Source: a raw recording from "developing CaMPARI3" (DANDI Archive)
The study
CaMPARI is a fluorescent calcium sensor that violet light converts permanently from green to red while calcium is high. It also dims reversibly on binding calcium, opposite in sign to GCaMP. To develop CaMPARI3, the authors expressed CaMPARI1 and candidate variants in mice with viral vectors and compared them by two-photon imaging of living visual cortex.

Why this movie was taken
It is one of many such recordings. Mouse phpV17-1 (P60) received variant 17 by retro-orbital injection of a PHP.N-capsid virus. Imaging was at 950 nm, 30 frames/s, 180 µm deep by the recording's name, during visual stimulation of unstored type and timing; no violet-light times are given. Left: fluorescence (darker when calcium rises). Right: same area, fall below each pixel's 85th percentile in noise units (whiter when dimmer). The clip covers 0 to 59.6 s, 0.4 s per frame (12 raw frames averaged), from raw frames 1-1800 of 9640; 172x172 px crop enlarged 2-fold, smoothed, fixed contrast, no motion or bleaching correction. Crop and excerpt were chosen using the authors' traces, not at random. Movement, bleaching, stray light or vessel shadows can also show on the right. No scale; orientation may be altered.

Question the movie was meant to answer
Does this variant's fluorescence change in living cortex during visual stimulation, and if so where, when and in which direction?

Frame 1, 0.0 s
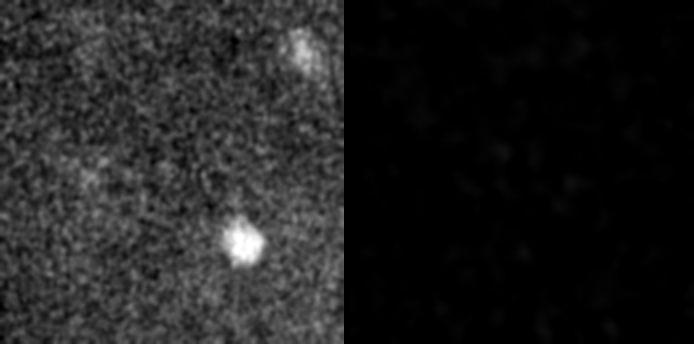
This is living mouse visual cortex, about 180 µm down, which is probably layer 2/3. Here, neurons receive input from thalamus and neighbouring cortex. When a neuron fires, voltage-gated channels admit calcium, which buffers, pumps and exchangers then clear over a few hundred milliseconds or more. Variant 17 reports that calcium: in the CaMPARI design, calcium-bound calmodulin grips a partner peptide and alters a circularly permuted Eos-type fluorophore, dimming it until calcium leaves. Activity should therefore appear as transient darkening of a cell body. Violet conversion is a separate, permanent readout, and nothing here shows it in use.

Expression looks sparse or very uneven, as can happen when a blood-borne capsid delivers different doses to different cells. One compact soma, probably a neuron, stands far above the neuropil; a second is dimmer, and a faint patch may be a weakly expressing or out-of-focus cell. Brightness differences between cells reflect expression and focus as well as calcium, so they do not rank activity.

The bright soma is filled with sensor signal and the dimming map is nearly empty, so it sits near the upper end of its own range, consistent with low resting calcium. Whether a stimulus is on is unknown. The test is whether this soma dims and recovers while its surroundings do not.

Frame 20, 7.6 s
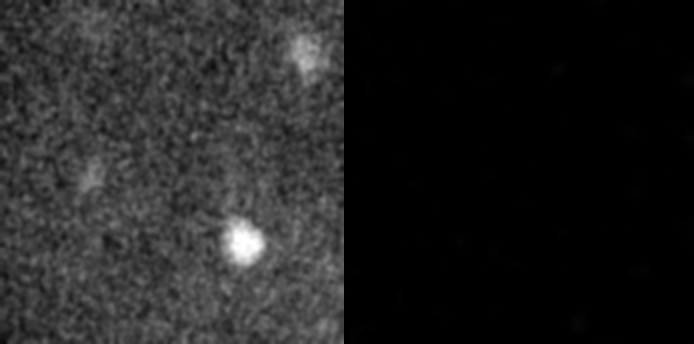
The labelled neurons stay at calcium rest through these seconds. The bright soma keeps its full signal, and the dimming map shows nothing above flicker there or over the dimmer cell, so neither neuron shows a calcium load big or long enough to dim the sensor detectably. Pumps and exchangers are probably holding cytosolic calcium low, leaving most of variant 17 calcium-free and bright.

This is not proof of silence. Layer 2/3 pyramidal cells are known to fire sparsely and often only for preferred stimuli, and one or two spikes could be lost in noise and 0.4 s averaging. Equally, no effective stimulus may have been shown yet.

The faint patch recurs in the same place, which supports a real, weakly labelled or out-of-focus structure. The dimmer cell intermittently shows a tapered extension, possibly a proximal dendrite. This quiet stretch gives a steady baseline for judging later dips.

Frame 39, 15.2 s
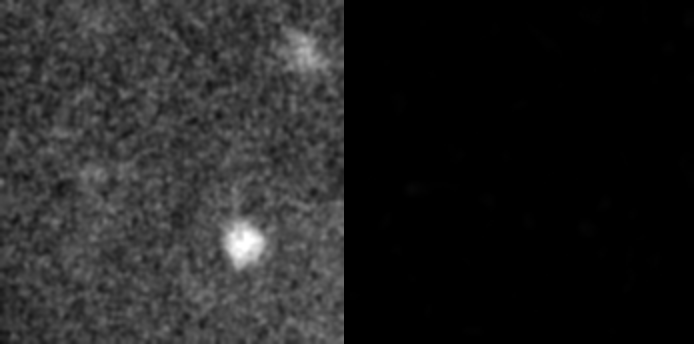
Neither labelled neuron shows a detectable calcium rise, so the system is still at rest after 15 s. The bright soma keeps its signal from frame to frame, its slight mottling at the end staying within the flicker, and the dimming map stays empty over both cells. A sustained burst should have left a dip lasting several frames, so any firing here was probably too sparse or brief for variant 17 to report. The steady signal also argues against strong bleaching of the sensor so far.

The dimmer cell's outline changes direction between frames, tapering one way and then the other. My earlier suggestion of a proximal dendrite is therefore weakened, because photon noise on a weakly labelled or out-of-focus cell explains it as well. A faint streak next to the bright soma could be a process leaving it, but it is too close to the noise to trust.

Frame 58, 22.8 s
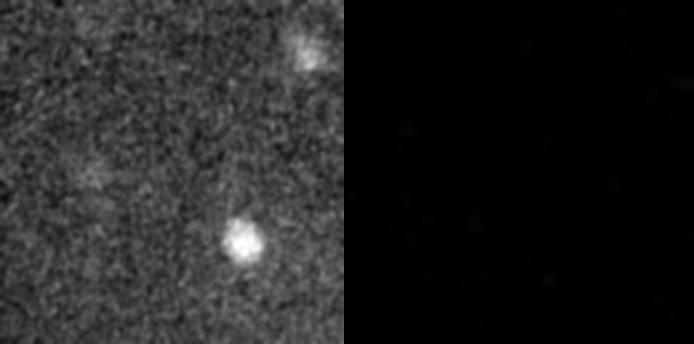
The labelled neurons remain at calcium rest through about 23 s. The bright soma keeps its signal and the dimming map shows no patch over either cell that outlasts the flicker, so most of variant 17 there is probably still calcium-free. The steadiness also excludes a substantial lasting loss of the unconverted sensor, as strong bleaching or violet conversion would cause. Both somata hold their positions, so the tissue is stable enough here that a later dip confined to one cell would be hard to blame on movement.

The weakly labelled patch fades and returns between frames, but by no more than the surrounding neuropil flickers, so this is not a calcium event. The faint streak beside the bright soma is visible again at the end, in about the same place. That slightly strengthens the case for a dendrite, though it is still near the noise.

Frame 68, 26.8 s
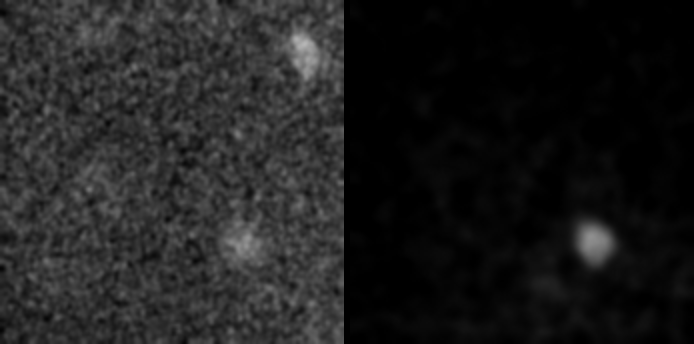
A wave of calcium entry now seems to sweep through the tissue, and the bright neuron is caught near its leading edge. Its soma is still full at 24.0 s, starts to dim around 24.6 s, has lost half its contrast by 25.6 s and keeps only about a third by 26.8 s, the direction expected if calcium enters faster than pumps and exchangers remove it. The decline takes about two seconds, so it is no single spike.

The neuropil dims in order of place. It begins on the bright soma's side of the field at about 24.6 s and reaches the second cell's side about 1.5 s later, a front crossing roughly four soma diameters per second. If a soma is 10 to 12 µm wide, that is about 2 to 3 mm/min, the pace of spreading depolarization, which travels at millimetres per minute (PMC8044138). There, leaking potassium and glutamate depolarize the next stretch of tissue and calcium floods in; in injured mouse cortex, somata likewise lit up at the leading edge with a spreading neuropil signal (PMC11782206).

The dimmer cell keeps its signal and its place, so light is not being lost over the whole field at once. The bright soma also falls ahead of the neuropil touching it, which a passing shadow would not readily do. A shift in depth remains possible. Recovery and stimulus timing are not yet known.

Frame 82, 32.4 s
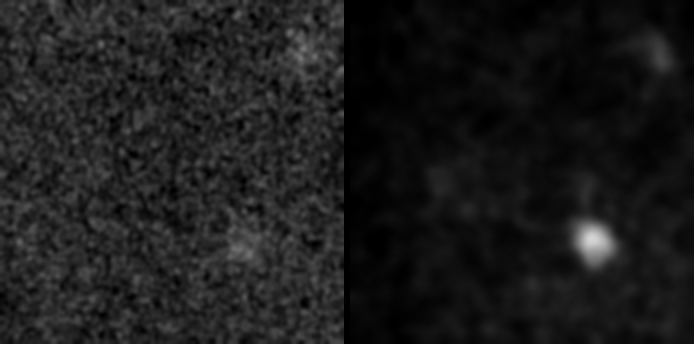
The wave reaches the second neuron, while the bright one stays dim. The second soma begins to fade at about 27.1 s, has lost half its contrast by 28.6 s and three quarters by about 30 s, trailing the bright soma by some three seconds. The faint patch dims between about 26 and 29 s, and the neuropil keeps darkening on every side. Calcium rising in cell bodies and neuropil in sequence is what spreading depolarization does; ordinary visual responses would pick out preferred cells and fade within seconds.

The second cell fades in place: its outline keeps its size as it weakens, and the dimming is roughly centred on its soma, lopsided only as far as noise allows. This gives little support to slipping in depth, which should blur or shrink the cell or bring new ones into view, and no new structure appears. A small movement could still add to the loss.

The bright soma now keeps only about a fifth of its contrast. CaMPARI1 saturated with calcium keeps about a seventh of its brightness (PMC6202339), so variant 17 is probably approaching calcium saturation, if its range is similar. Bleaching or violet conversion would not be expected to travel across the field. A thin process rising from the bright soma appears in the dimming map from about 30 s, so a proximal dendrite probably loads with calcium too.

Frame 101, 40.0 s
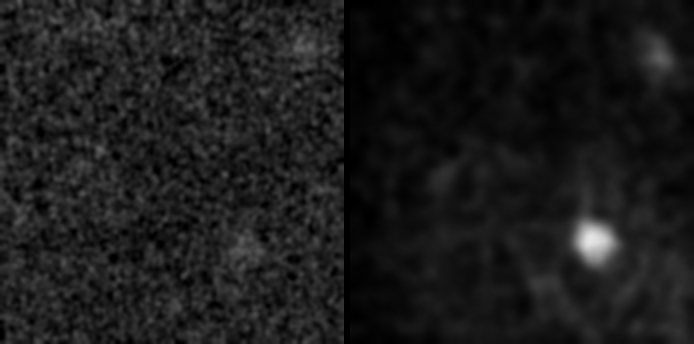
Both labelled neurons remain dim, which fits calcium held high after the wave has passed. The bright soma falls a little further, to about a seventh of its starting contrast, the second to about a quarter, and the faint patch loses most of its contrast too. The bright soma thus sits near the floor expected of a saturated CaMPARI1-type sensor, and near such a floor separate bursts could no longer show as dips.

Being low for 13 s is too long for slow sensor release alone: purified CaMPARI1 lets go of calcium with a half-time near 2.4 s (from the rate in PMC6202339). It is not too long for spreading depolarization, where ion gradients collapse and pumps need time and energy to rebuild them; in injured mouse cortex the neuronal calcium wave lasted about 32 s at half height (PMC11782206).

The neuropil has darkened most where it was brightest, so its original pattern is almost levelled. Simple bleaching would not explain the sudden, travelling onset. Lost focus or light is not excluded, but both somata are still faintly visible in their old places. By 40.0 s thin streaks near the bright soma join the dimming map, and the one leaving the soma recurs, as expected if its dendrite shares the calcium load.

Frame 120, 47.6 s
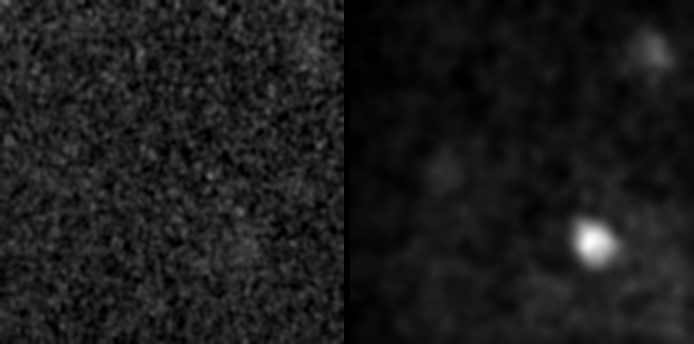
Neither labelled neuron regains its resting signal, so nothing yet shows calcium being cleared and variant 17 brightening again. The bright soma has been dim for about 20 s and fades a little more, barely standing out from the neuropil from 44.0 s. The second cell flickers near the noise at about a quarter of its earlier contrast. The neuropil is almost at its floor, falling by less than one unit in ten of its total loss over this interval.

The steep fall followed by a long trough suits tissue that is still depolarized, with calcium entry outpacing clearance. Twenty seconds remains within the duration reported for neuronal calcium in spreading depolarization, so the missing recovery does not argue against it. Some bleaching, altered blood flow or a change in focus could add to the slow residual decline.

The thin streaks near the bright soma largely vanish by 41.2 s and return only faintly, so they add little about neurites. The process at the soma recurs weakly in the place where it stood before the wave, which keeps the dendrite reading plausible.

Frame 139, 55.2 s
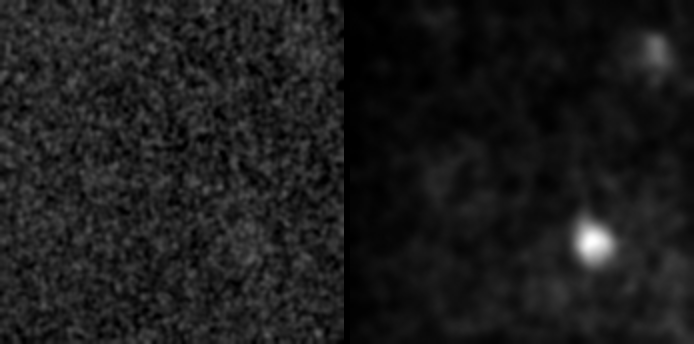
Both labelled neurons stay dim about 30 s after the bright soma began to fade, but the slow darkening around them has stopped. The neuropil reaches its lowest level near 50 s and is slightly brighter by 55.2 s, by roughly a tenth of what it lost. The bright soma's patch in the dimming map stops strengthening at about the same time, while the second cell's does not change. This could be the first clearance of calcium as pumps rebuild ion gradients, but a rise this small is no larger than the neuropil's drift before the wave.

A trough of this length fits spreading depolarization, whose calcium wave lasted about 32 s at half height in injured mouse cortex (PMC11782206). Tissue settling at a new depth would also leave a plateau, though it would not readily explain why the loss crossed the field as a front. A violet exposure should leave a step everywhere it fell at once, and none is documented.

A short point of dimming beside the bright soma at 54.0 and 55.2 s lies where its process left the cell, so it could be the base of the dendrite. No reversible, stimulus-linked response has been shown so far.

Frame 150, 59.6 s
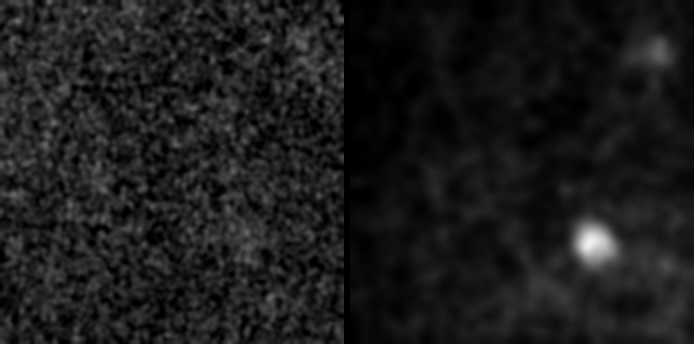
Both labelled neurons end the clip still dim, roughly 35 s after the bright soma began to fade, so variant 17 has not returned to its bright, calcium-free state. The upturn is slight: the neuropil holds about a tenth of its loss regained, and the bright soma's and faint patch's signals in the dimming map ease a little, while the second cell's stays level. If this is calcium clearance, it is only beginning, and baseline drift could explain it as well.

The sequence over this minute best fits a spreading depolarization, or a very similar slow calcium wave: a quiet baseline, a front crossing neuropil and two cells at a few soma diameters per second, a fall near the sensor's expected floor, and a long trough. Only a recorded voltage shift or later recovery could confirm it. Movement in depth with reduced light is the main alternative; tonic calcium of another cause, violet conversion and bleaching explain the travelling onset less well.

The point beside the bright soma fades after about 57 s. The direction of the change matches a calcium rise, but a wave that engages cells and neuropil alike is not an ordinary visual response, and without stimulus times it cannot be tied to vision.

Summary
Variant 17 reports calcium inversely: when calcium enters, calmodulin binds it and the sensor dims; as pumps and exchangers remove calcium, it should brighten again. In this sparsely labelled cortex, one bright soma, a dimmer cell (both probably neurons) and a faint patch stand out from the neuropil. Until about 24 s they keep their signal, consistent with low resting calcium. From about 24.6 s a front of dimming crosses the field at roughly four soma diameters per second, perhaps 2 to 3 mm/min. The bright soma loses half its contrast by 25.6 s, the second cell by 28.6 s, and the neuropil darkens in the same order of place. Contrast falls to about 13% and 25% of baseline, near the one-seventh expected of calcium-saturated CaMPARI1 (PMC6202339). Both cells stay dim to 59.6 s, with at most a slight upturn in the neuropil after about 50 s. Speed, spread and duration fit a spreading depolarization, in which ion gradients collapse, neurons fill with calcium and the disturbance passes to the next tissue. The movie records no voltage, so this is an inference. The cells dim in place without clear blurring, which makes a shift in depth less likely but does not exclude it.

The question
The movie answers partly. Variant 17's fluorescence does change: it falls in both cells, the faint patch and the neuropil, in the direction of a calcium rise, starting on the bright soma's side at about 24.6 s and reaching the second cell at about 27.1 s. Frames at 0.0 and 15.2 s show the baseline; 25.2, 26.8 and 30.4 s show the wave; 47.6 and 59.6 s show the long trough. A wave that takes in cells and neuropil alike is unlike an ordinary visual response: in another recording of this variant in the same mouse, one soma dims by about a quarter and recovers within some 6 s while the neuropil stays nearly flat. Without stimulus times, nothing here can be tied to vision. The clip neither establishes a visual response nor shows that the variant fails.

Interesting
1. The dimming travels. Spreading depolarization explains the order, the pace and a trough of more than 30 s; in injured mouse cortex the neuronal calcium wave lasted about 32 s (PMC11782206), and a spreading wave after seizures moved at 68 µm/s (PMC10809036). I hold this with moderate confidence. A slow voltage recording, a wider field showing the front, or a calcium-insensitive marker would separate it from tissue tilting in depth.

2. A faint process joins the bright soma before the wave when frames are averaged, and a streak in the same place enters the dimming map from about 30 s. A dendrite sharing the soma's calcium load would do this, though the signal is only about twice the noise. A depth stack would show whether it joins the soma.

3. What started the wave is unknown. Intense local activity, a seizure, a blocked vessel or damage from strong imaging light could each do it; these are guesses. The rest of the recording would show whether the cells recover, and blood flow or voltage measured alongside would point to the trigger.

